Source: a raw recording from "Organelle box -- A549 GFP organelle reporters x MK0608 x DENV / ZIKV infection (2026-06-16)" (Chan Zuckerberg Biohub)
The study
Live human A549 lung adenocarcinoma cells, each well with one GFP organelle marker and one mCherry virus reporter, are filmed with or without dengue or Zika virus, in the antiviral MK-0608 (blocks viral genome replication) or its solvent DMSO.

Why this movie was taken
It is one field of well A2, uninfected with DMSO, the control for the dengue and drug wells; nobody chose it for what it shows. Top left: GFP-TOMM20, mitochondrial outer membrane (maximum projection, perhaps not the cells' whole depth). Top right: label-free phase, one plane. Bottom left: mCherry pAL40, a dengue infection sensor; from general knowledge, such sensors sit in the endoplasmic reticulum and enter the nucleus once the viral protease cuts them. Bottom right: merge, GFP green, mCherry magenta. Spinning-disk confocal, 0.353 µm per pixel in the caption, fluorescence reduced in size. Only 4 frames, at 0, 6, 12 and 18 h after the first, so cells can move, divide or detach unseen. Fixed contrast, gamma 0.7; bright parts can saturate. Bleaching, drift and focus are uncorrected.

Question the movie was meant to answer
Without virus or antiviral, how do the mitochondria, the sensor signal and the cells look, and what, if anything, changes over 18 h?

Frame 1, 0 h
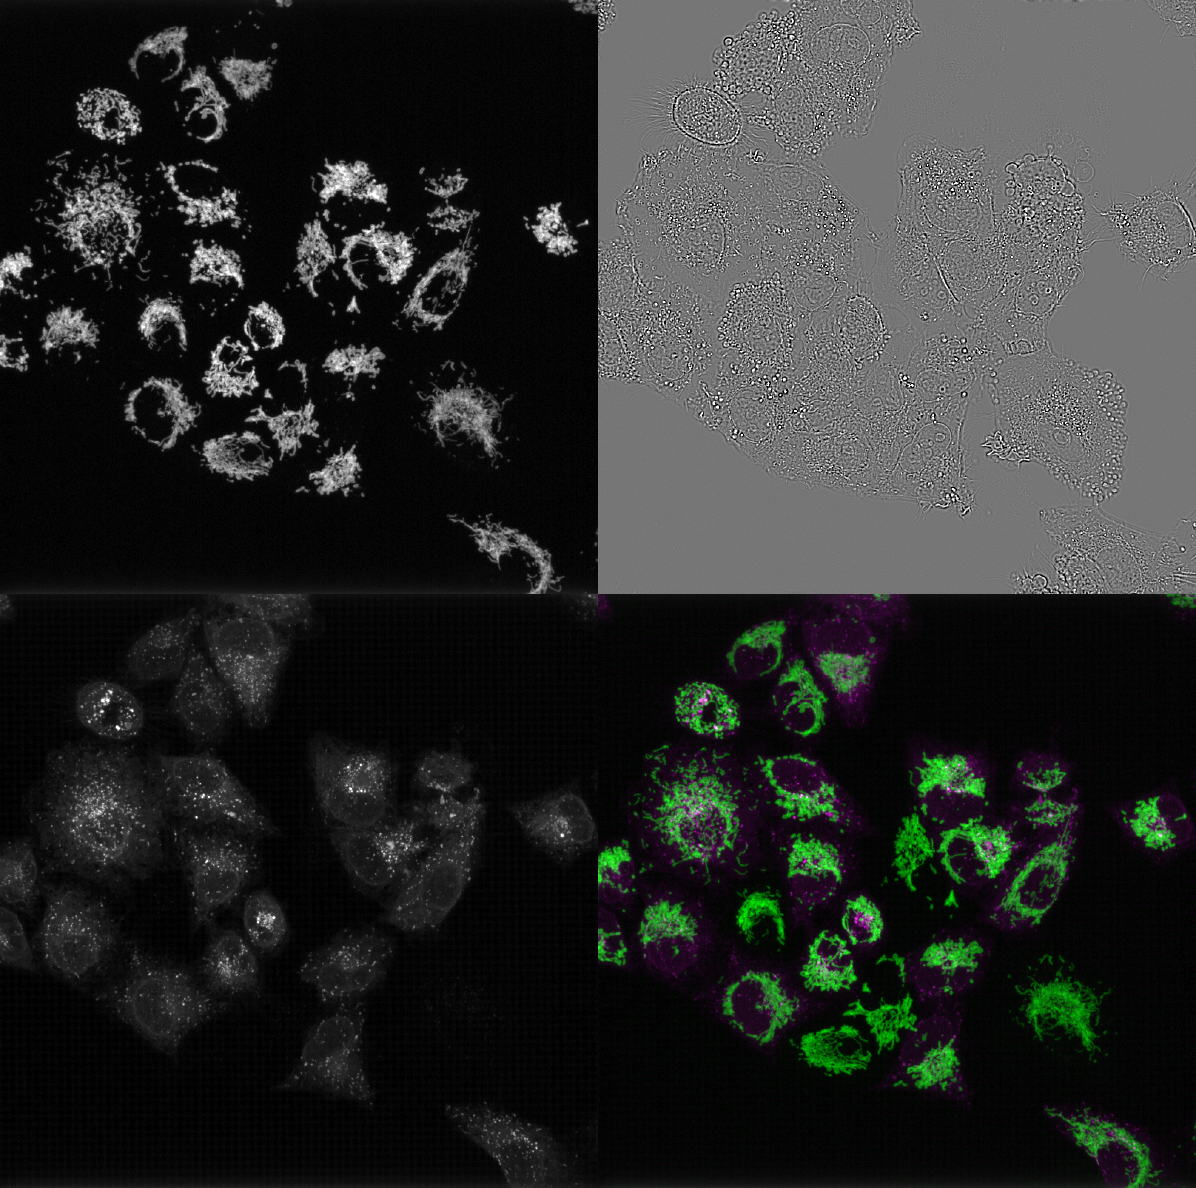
These A549 cells are lung-derived epithelial cells growing as a cohesive island with a few outlying cells. TOMM20, part of the import complex of the mitochondrial outer membrane, outlines tubules that fuse, divide and travel along microtubules. The dengue sensor should stay tethered to the ER until viral protease frees its mCherry to enter the nucleus, the design of a published dengue reporter (PMC9640912). With neither virus nor drug, this well asks how much the organelles, sensor and cells change on their own over 18 h.

At the start most cells look well spread and healthy. Their mitochondria are mainly short to long tubules packed around the nucleus, often as a cap on one side, probably near the centrosome; the flattest cells also send single tubules outward. Two cells are probably dividing. One rounded cell on the island's upper edge hangs on by retraction fibres, its short mitochondria surrounding a clear centre; it is probably in mitosis, although a detaching cell could look similar. At the island's upper right a blebbing pair holds two mirror-image mitochondrial masses that face each other across a narrow gap, with a thin mitochondrial link and bright sensor spots between them. This is probably late cytokinesis, with the mitochondria shared between the daughters.

The sensor is dim and diffuse with bright puncta, perhaps mCherry accumulating in lysosomes or aggregates. Several nuclei already match their cytoplasm, but none clearly outshines it, as expected without protease. Several cells with clear mitochondria show almost no sensor, so expression is mosaic and those cells could not report infection. Phase shows many refractile droplets or vesicles, and some cells are rimmed with beads that bulge past the cell edge like surface blebs, so these belong to the uninfected baseline.

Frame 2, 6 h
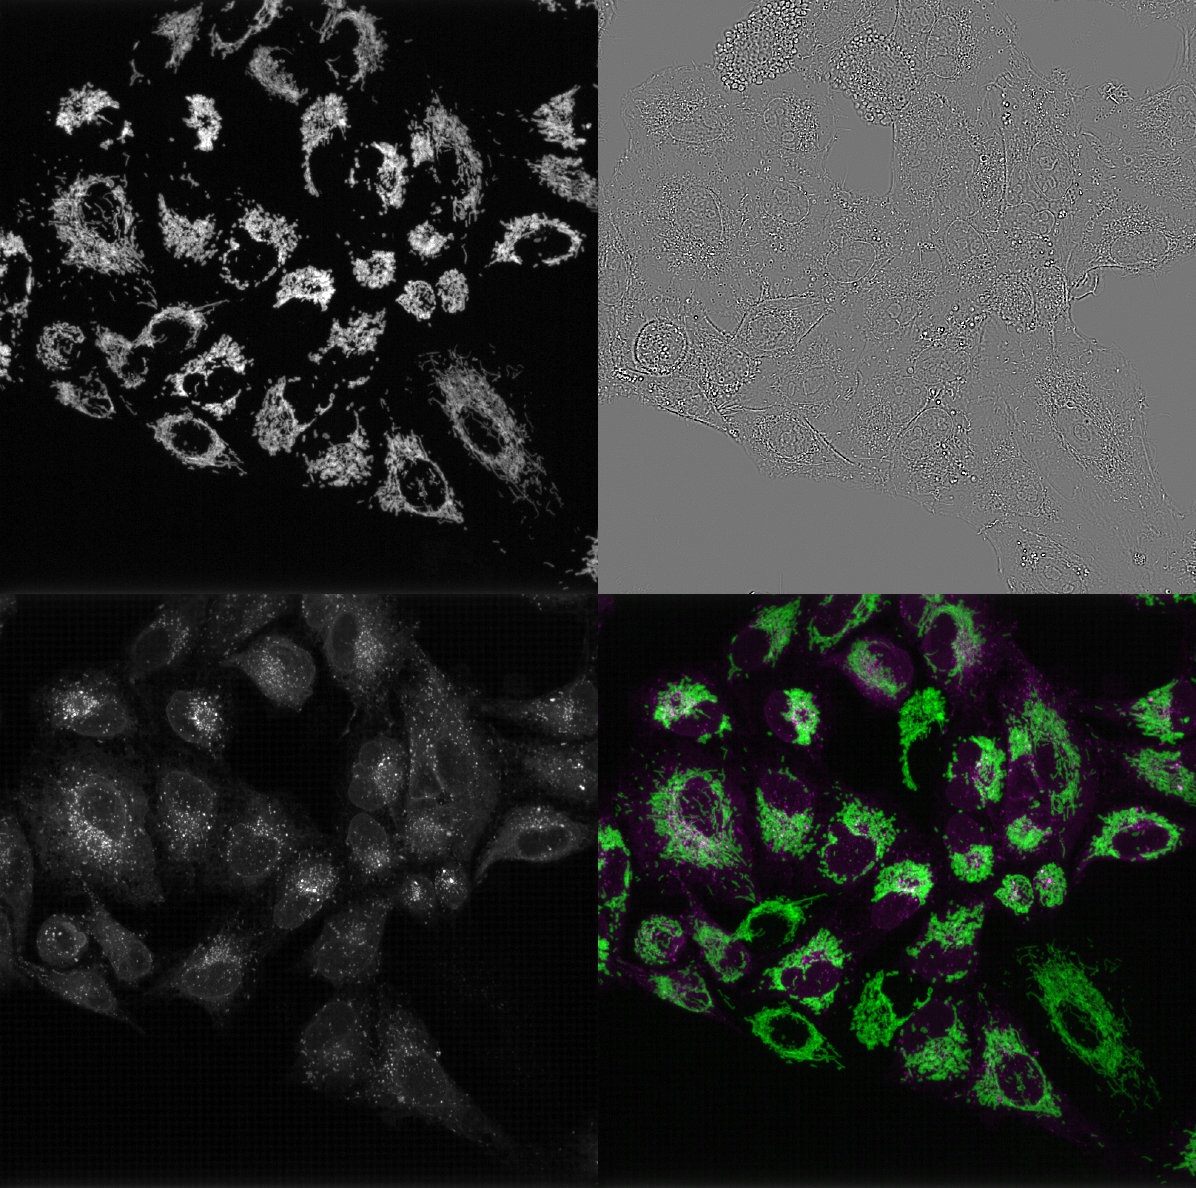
The island is growing and its cells are rearranging: they have spread into much of the gap on its upper right, leaving a small enclosed hole, and the covered share of the field rises from about 57% to 71%. Division and migration both probably contribute. The rounded cell has gone; near its place lie two spread cells with similarly bright sensor puncta, consistent with daughters and supporting mitosis, though 6 h is too long to prove it. The blebbing pair has gone too, and smooth, spread cells occupy its place, which fits a finished division better than death. Two small, compact cells side by side near the right of the island are probably also recent daughters. Another cell has rounded up at the lower left.

The flat, nearly sensor-negative cell at lower right has elongated, and its mitochondria now run as long tubules along that axis, probably following realigned microtubules. Mitochondria elsewhere remain tubular, even in two cells at the upper edge whose margins are studded with refractile beads, probably surface blebs or vesicles.

The sensor is still mainly cytoplasmic and punctate. As at the start, several nuclei look as bright as nearby cytoplasm, or slightly brighter. Without virus this is background, perhaps from cell thickness or some free mCherry.

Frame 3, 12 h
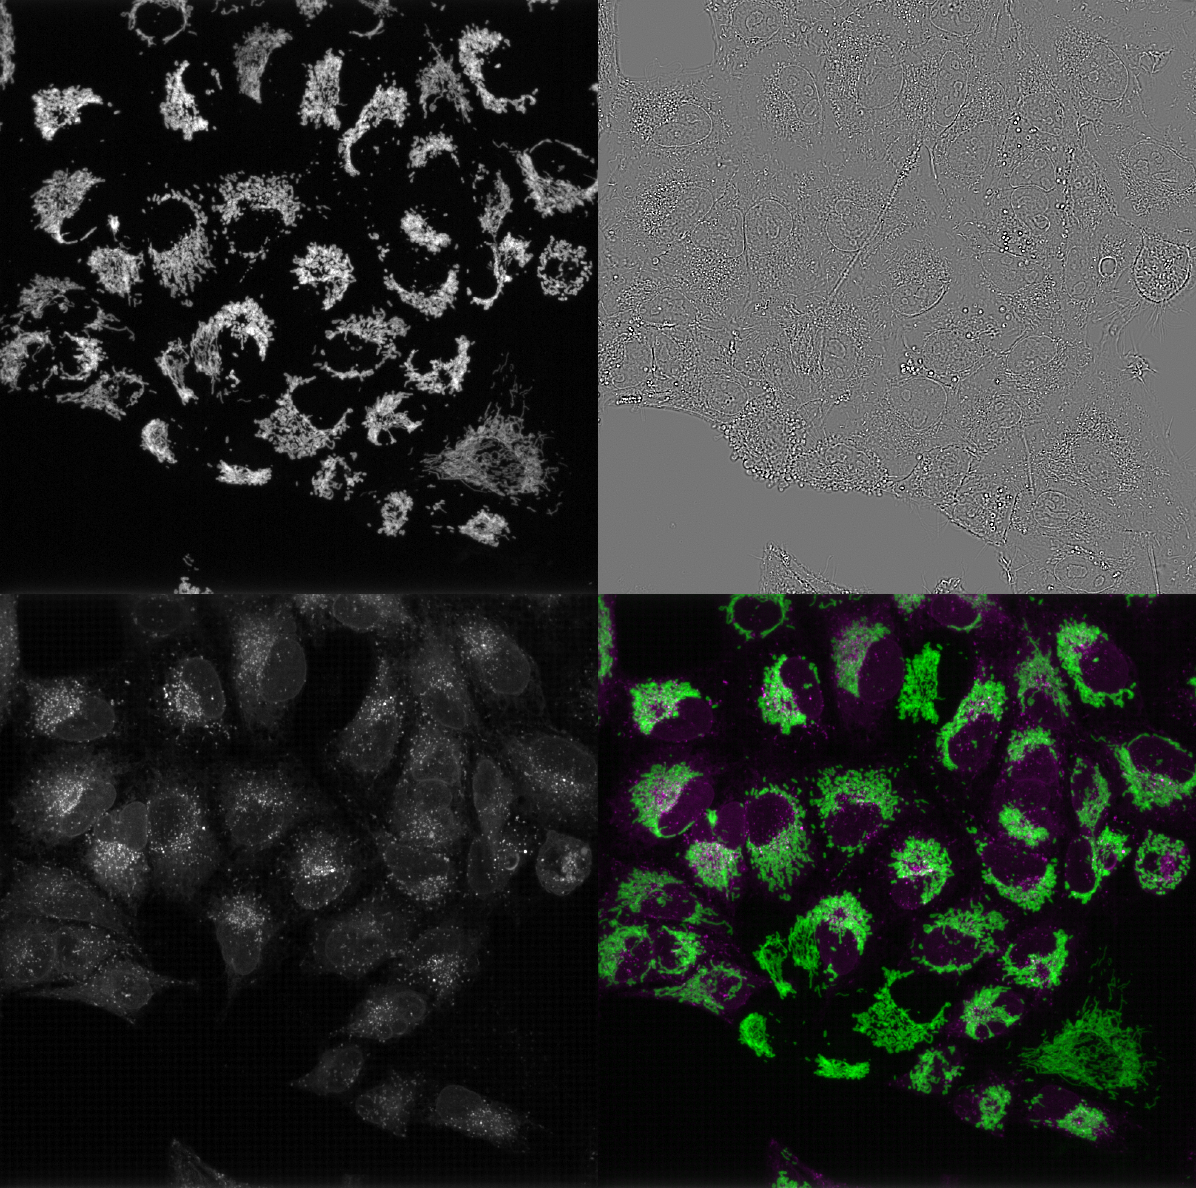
The cells keep dividing and migrating, turning the island into an almost continuous sheet that covers about 81% of the field: the remaining gaps on its upper side have nearly closed, while the lower-left edge stays free. The rounded cell at lower left is gone and spread cells lie near its place, and the two compact neighbours are no longer recognisable as a pair. Both changes fit mitotic exit and respreading, though identities are uncertain after 6 h. Another cell, at the right margin, has rounded up on retraction fibres, with short mitochondria around its periphery; it is probably in mitosis.

At the lower edge, two sensor-negative cells with compact mitochondrial caps flank the former position of one such cell, so they may be its daughters. Both are studded in phase with refractile beads that bulge past the free edge, more like surface blebs than stored vesicles; cells that have just divided often bleb, though these could be another kind of vesicle. The flat cell at lower right has broadened and its mitochondria fan out, so its earlier elongation was reversible, probably a passing migratory shape.

Mitochondria remain tubular, and sensor puncta still cluster beside nuclei. Several nuclei faintly match or exceed their cytoplasm, a background that must not be scored as infection.

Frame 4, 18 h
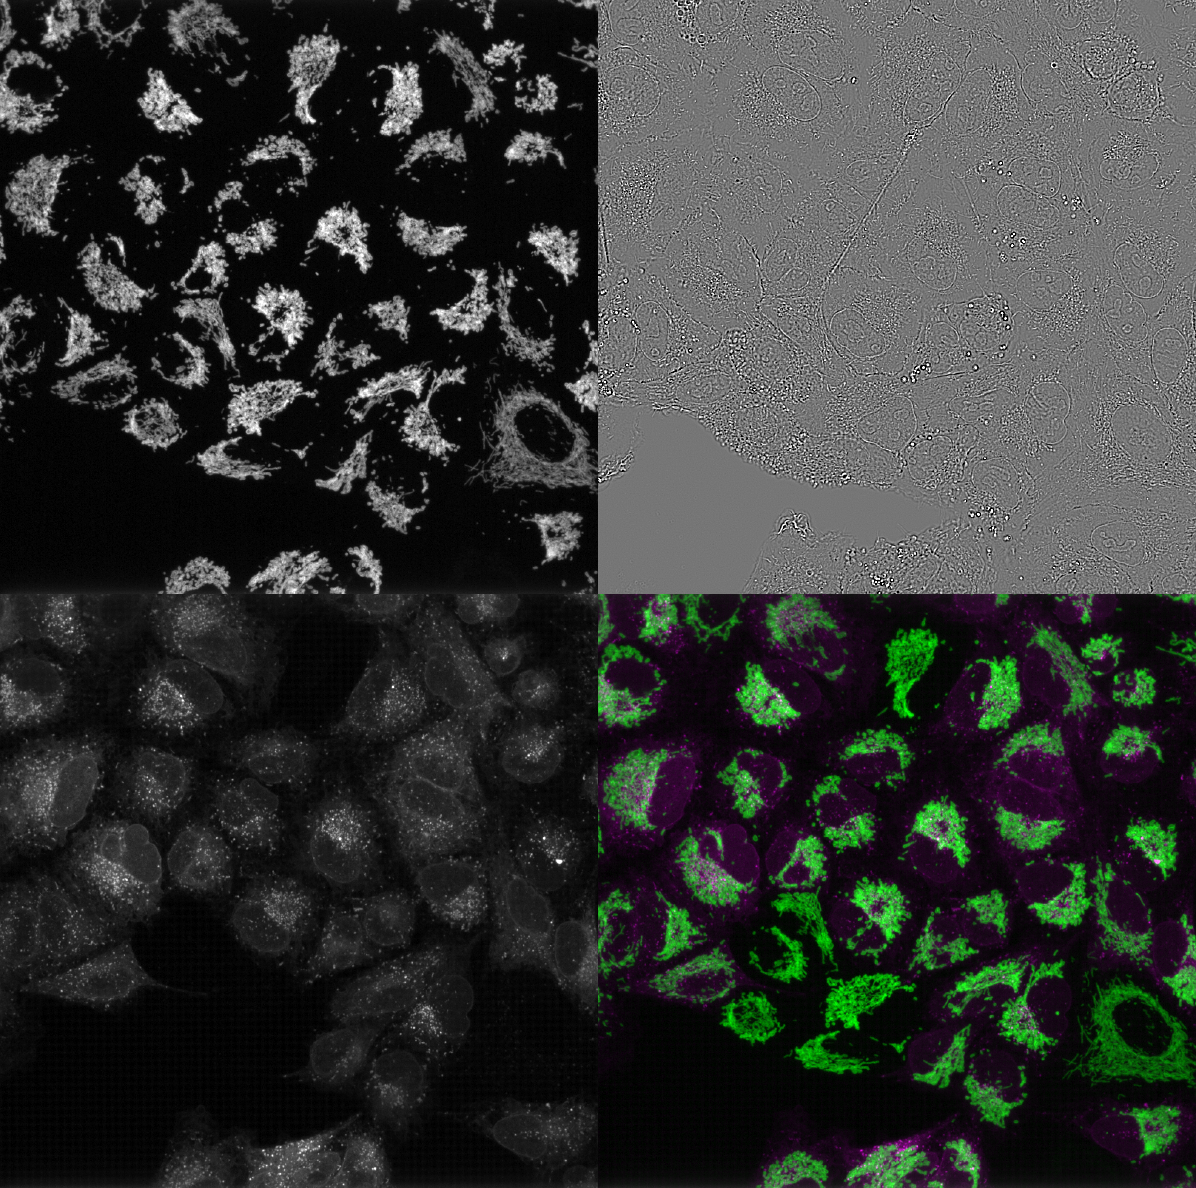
The sheet closes further as cells move into its remaining gaps: the last bare patch at the upper left is now covered, and several sensor-positive cells that barely entered the field at 12 h have advanced to narrow the lower gap to a wedge. The rounded cell at the right margin is gone, as expected if it finished mitosis, though its daughters cannot be identified. Two small, compact cells side by side at the upper right may be new daughters.

The two sensor-negative cells at the lower edge have loosened their tight mitochondrial caps, one into a broad ring and one into elongated tubules. This fits respreading after division. The flat cell at lower right still has long tubules, now encircling its large nucleus.

Mitochondria show no general fragmentation. The sensor stays largely cytoplasmic and punctate, with several faintly filled nuclei. Over 18 h, then, untreated cells crowd, divide and reshape, but these frames show no clear nuclear switch in the sensor.

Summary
These A549 cells behave as a growing epithelium: they divide, respread and migrate until they cover most of the free surface. At 0 h they form an island with a few outlying cells. More cells fill its gaps by 6 h, the sheet is almost continuous by 12 h, and only a wedge at the lower left remains bare at 18 h; cells cover about 57, 71, 81 and 88% of the field in turn. Rounded cells at 0, 6 and 12 h are each gone by the next frame. Spread cells near the first two sites suggest completed mitoses. A blebbing pair at 0 h, with mirror-image mitochondrial masses across a narrow gap, was probably caught in late cytokinesis, though no division can be followed from start to end.

TOMM20 shows mitochondria that stay largely tubular while they change arrangement. Caps beside the nucleus loosen or turn into rings, and one flat cell's network is fanned at 0 h, elongated at 6 h, fanned again at 12 h and spread around its nucleus at 18 h. This probably follows cell shape and microtubule layout. The dengue sensor remains mainly cytoplasmic and punctate, as expected without viral protease, and some cells carry almost none.

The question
The movie answers the question partly. All four frames show tubular mitochondria without general fragmentation, a mosaic, mostly cytoplasmic sensor, and cells that crowd without obvious widespread death. The main change is sheet closure, clearest between 0 and 12 h. In every frame, including 0 h, some nuclei match or slightly exceed the adjacent cytoplasm, and this faint background shows no steady rise over 18 h. Its cause is unknown. It sets a floor for scoring infection that a real switch clears easily: in a dengue-infected well of the same set, many nuclei are several-fold brighter by 18 h.

Six-hour gaps cannot resolve mitochondrial fusion and fission, division rate, cell loss or most cell identities. Two other fields of this well also closed (71 to 92% and 69 to 96% covered), but they are not independent replicates, so the baseline's spread between wells and any drug effect remain open.

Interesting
1. A long, straight process, roughly 60 µm, crosses several cells at 12 and 18 h, apparently starting beside a sensor-negative cell whose mitochondria taper toward it at 18 h. It could be a migratory tail, a nanotube or a ridge between cells. Its persistence is fairly certain, its owner and identity much less so. Minute-scale imaging with membrane and tubulin labels would distinguish these.

2. Sensor puncta gather beside the nucleus, often near the mitochondrial cap. mCherry stays fluorescent in lysosomes (PMC3931630), so they may be lysosomes rather than ER, which would reduce the usable reporter. In the infected well, puncta persist after the diffuse cytoplasmic signal has gone and the nuclei have filled, as expected of a pool the protease cannot reach. The location is clear, the identity a guess. LAMP1 and ER markers, or blocking autophagy, would test it.

3. Cells studded with refractile beads often border free space: the upper edge at 0 and 6 h, the lower edge at 12 and 18 h. Many beads bulge past the cell edge and contain no mitochondria, so they may be surface blebs, and two such cells at 12 h are probable daughters. One similar cell lies inside the island at 0 h, and a single focal plane may bias this. I am moderately sure of the location, not the cause. A membrane dye with an actin label would identify blebs, and a neutral-lipid dye would identify droplets.

